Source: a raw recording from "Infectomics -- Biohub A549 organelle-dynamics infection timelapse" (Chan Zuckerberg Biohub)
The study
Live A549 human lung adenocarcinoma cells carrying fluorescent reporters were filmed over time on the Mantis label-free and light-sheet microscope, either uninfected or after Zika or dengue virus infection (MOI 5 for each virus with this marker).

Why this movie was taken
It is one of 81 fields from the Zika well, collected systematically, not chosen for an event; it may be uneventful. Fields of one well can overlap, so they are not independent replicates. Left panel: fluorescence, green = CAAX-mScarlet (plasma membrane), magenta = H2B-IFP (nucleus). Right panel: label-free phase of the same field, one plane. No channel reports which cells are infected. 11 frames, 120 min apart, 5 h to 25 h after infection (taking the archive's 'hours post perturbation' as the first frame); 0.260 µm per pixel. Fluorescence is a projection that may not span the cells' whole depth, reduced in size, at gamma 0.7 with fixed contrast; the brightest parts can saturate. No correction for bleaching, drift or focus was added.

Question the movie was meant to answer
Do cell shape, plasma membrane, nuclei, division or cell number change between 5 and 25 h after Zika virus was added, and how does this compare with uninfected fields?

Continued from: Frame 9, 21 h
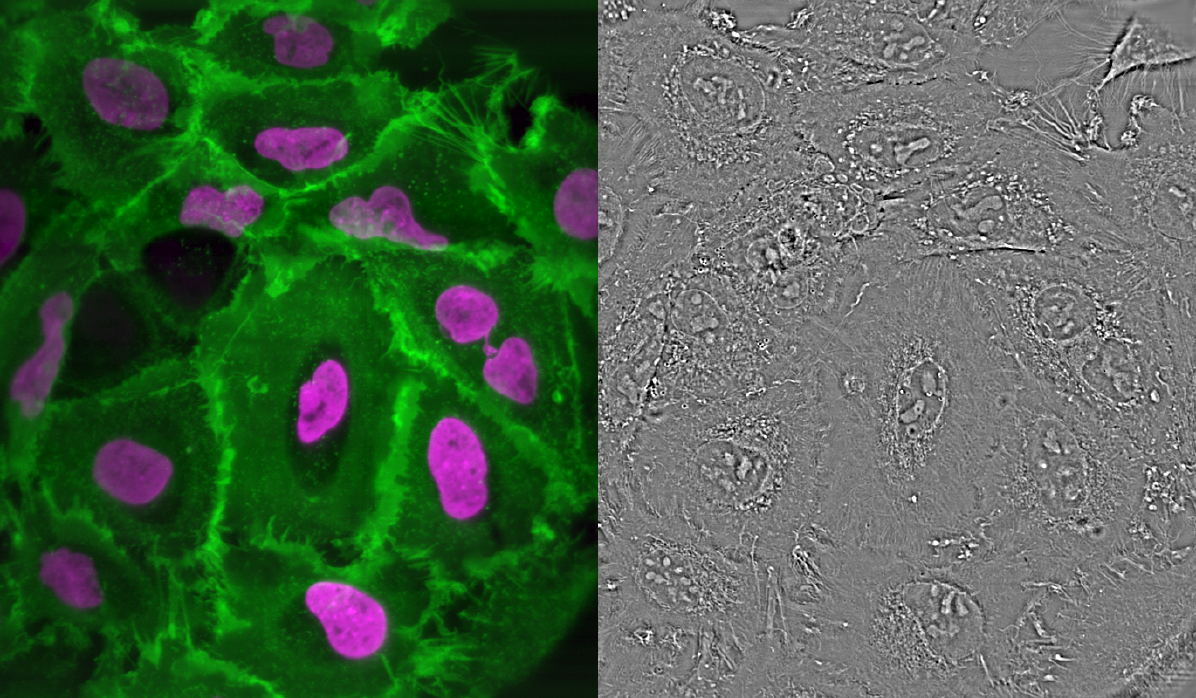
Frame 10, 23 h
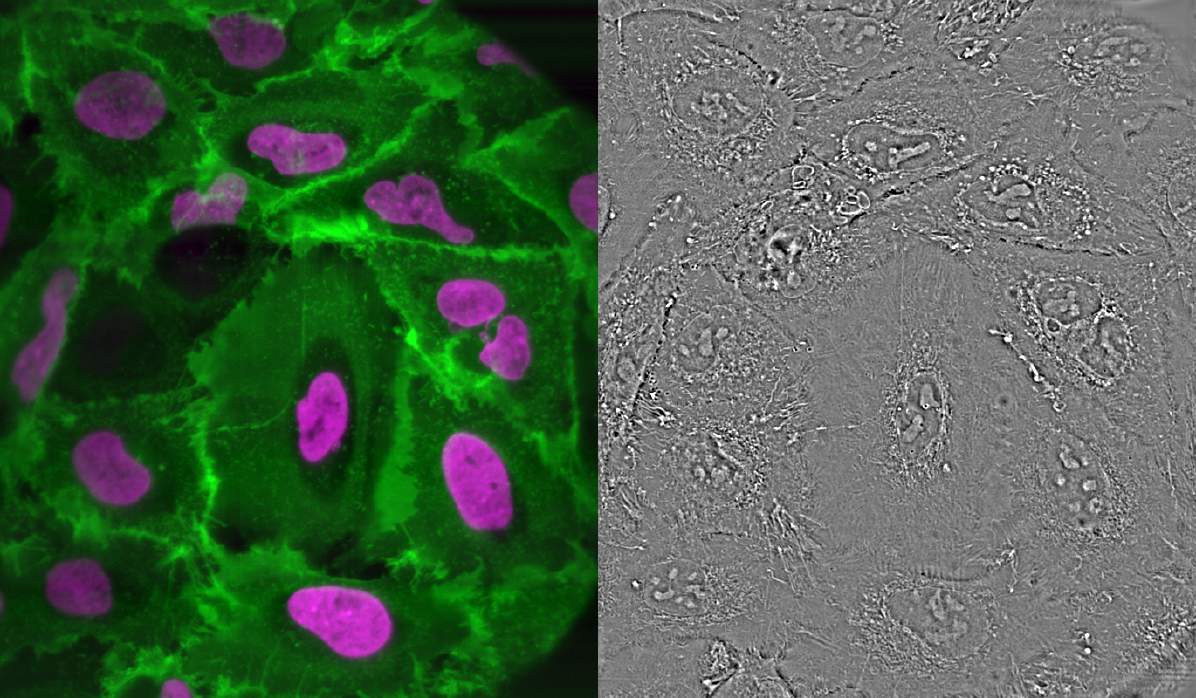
The sheet is repairing itself again at the upper right. The gap has closed and the fan of retraction fibres is gone; phase shows a well-spread cell there with a clear nucleus and nucleoli, so the triangular cell most likely respread rather than dying. The brightest cell is pushing broad, smooth CAAX-positive lamellae over its neighbours on both sides. Its ring has vanished, as expected of a transient macropinosome.

The H2B bridge now curves slackly between nuclei that have moved closer, with the micronucleus still beside it. The lower nucleus is notched toward a round, CAAX-poor area bordered by CAAX-rich membrane, perhaps a large vacuole or a packed organelle zone. Another nucleus, at the lower left, has become kidney-shaped. Zika replication compartments can indent nuclei in other studies, but crowding or cytoskeletal pull would do the same.

Phase shows the rimmed bodies near the earlier death more sharply, several of them clustered at the edge of the neighbour that lay against the dying cell. The coarse inclusion still sits against the weakly labelled upper daughter's nucleus. They could be vacuoles or engulfed corpse fragments. Damage, if any, remains local.

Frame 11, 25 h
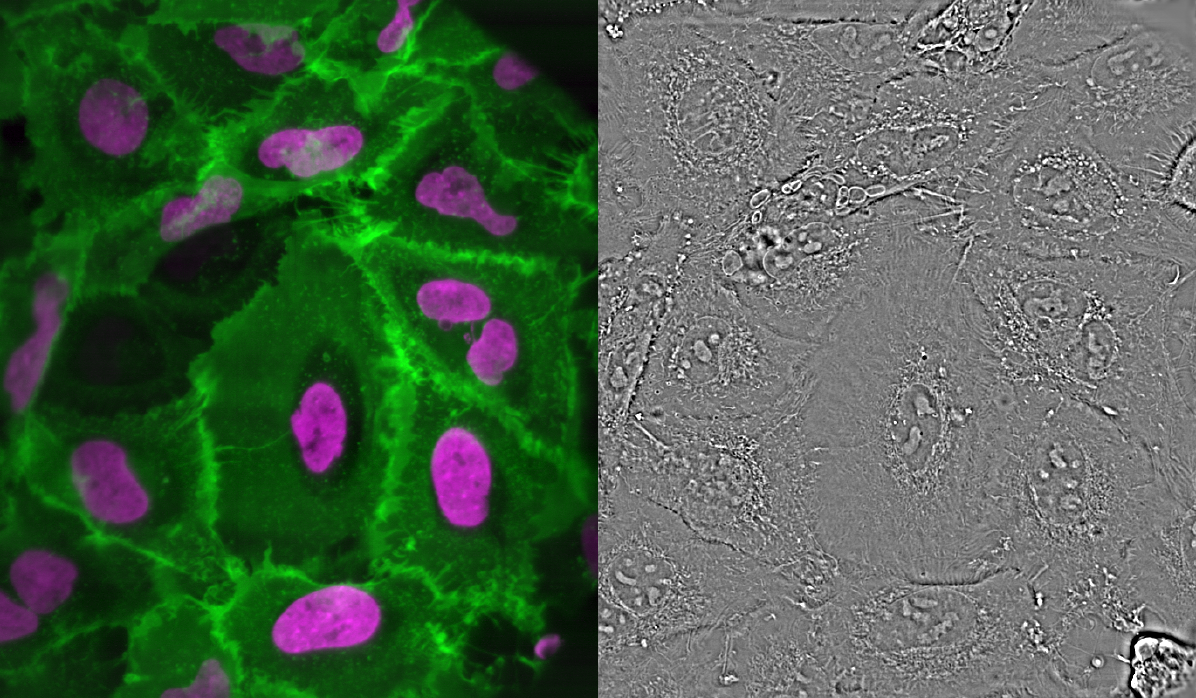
Isolated cells are rounding up at the edges of an otherwise intact sheet. At the lower right, a thick, knobbly, sharply rimmed body has drawn away from a ragged, CAAX-poor gap, with a small, dense H2B mass at its lit edge. Most of this cell lies beyond the illuminated area, so its chromatin is only partly seen: it may be dying with collapsed chromatin, or rounded in mitosis. At the right margin, another cell has contracted, leaving CAAX-positive fibres; this could be pre-mitotic rounding or stress.

The sharply rimmed bodies near the earlier death persist and are now clearer, strung along the neighbour's nucleus and edge. A coarse inclusion lies against the lobed nucleus of the weakly labelled upper daughter, which may be bent around it. They may be engulfed corpse material or vacuoles; Zika-driven vacuolation is possible but unproven.

The H2B bridge, micronucleus and bud survive some 18 h after division. Both nuclei lie inside one CAAX outline with no border between them, favouring a binucleate cell again. The lower nucleus has lost most of its notch as the neighbouring membrane-bordered zone disappeared, and the kidney-shaped nucleus has partly relaxed, so these dents were probably transient mechanical effects. By 25 h, damage remains scattered; similar isolated knobbly, rounded cells occur in uninfected fields, so these cases cannot be attributed to Zika.

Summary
These A549 cells form a motile, dividing sheet in which CAAX-mScarlet marks cell edges and H2B-IFP marks chromatin. Four divisions are supported: one cell condensed at 5 h and divided by 7 h, a lobed-nucleus cell probably divided between 7 and 9 h, a weakly labelled cell divided between 13 and 15 h, and a cell cut by the upper-left frame edge most likely divided between 15 and 17 h. In the first, a chromatin bridge probably stayed trapped between sister nuclei. It stretched at 9 h, was hidden at 13 h, reappeared at 15 h, and apparently persisted to 25 h with a micronucleus. The daughters probably ended as one binucleate cell, so cytokinesis likely failed.

Spreading cells closed most early gaps by 15 h, then filled new ones, including the upper-right gap between 21 and 23 h. One cell contracted at 15 h and probably died by 17 h, and neighbours covered the site by 19 h. Rimmed bodies and a coarse inclusion then appeared beside that site from 21 h. At 25 h another cell, mostly outside the lit area, was rounded and either dying or in mitosis. Most of the sheet remained flat and attached.

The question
The movie answers this partly. Cell shape and plasma membrane changed continually through spreading, retraction and resealing (5–15 h, 21–23 h), with no lasting sheet-wide change. Most nuclei stayed intact interphase ovals; the lobes, dents and bridge were confined to individual cells. All four supported divisions occurred by 17 h, but two-hour sampling can miss mitoses. About 20 nuclei are visible at both 5 and 25 h, although cells crossed the field edges, so this does not measure growth.

Three uninfected fields show the same main behaviours: gaps closing to about 1–3% of the area, cells rounding on retraction fibres and dividing, lobed nuclei, and isolated knobbly rounded cells. One possible difference is in phase: coarse, high-contrast texture rose from about 1–6% of the area at 5 h to 9–11% at 25 h in three Zika fields, two of them overlapping, but went from 5–7% to 3–4% in the uninfected fields. This is one threshold and one well each, with no infection marker, so it suggests more thick or granular cells late after Zika without proving an effect.

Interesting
1. The chromatin bridge outlasted division by about 18 h and was repeatedly pulled and slackened. It may have blocked abscission and generated the micronucleus. Unresolved bridges can make the cleavage furrow regress in other cells [PMC8699595]. In an uninfected field, a dividing pair kept a visible CAAX border between nuclei lying side by side, whereas none shows here. I am fairly sure of the bridge, less of the binucleate outcome. Faster 3D imaging with midbody, lamina and cGAS reporters would test both, and more matched uninfected fields would give bridge frequency.

2. The lobed mother's presumed daughters regained lobed nuclei by 11 h. The upper one became shallower then deeper again as it spread, and the lower one was drawn into a dumbbell about 40 µm long by 25 h. This suggests a heritable lamina or ploidy defect modulated by cell tension. My confidence is moderate, since mitosis fell between frames. Lobed nuclei also occur in uninfected fields. Lineage tracking, lamin staining, DNA measurement and actomyosin inhibition could separate these causes.

3. From 21 h, rimmed bodies cluster in or on the neighbour that lay against the dying cell, and a coarse inclusion sits against the nucleus of the weakly labelled upper daughter; coarse rounded bodies also fill a cell at the upper edge at 25 h. Those beside the death site could be engulfed corpse material, which fits their place and timing, or vacuoles. The bodies are clear, but their identity is not. ER, lysosome and apoptosis markers, followed by viral envelope staining in the same cells, would distinguish them.

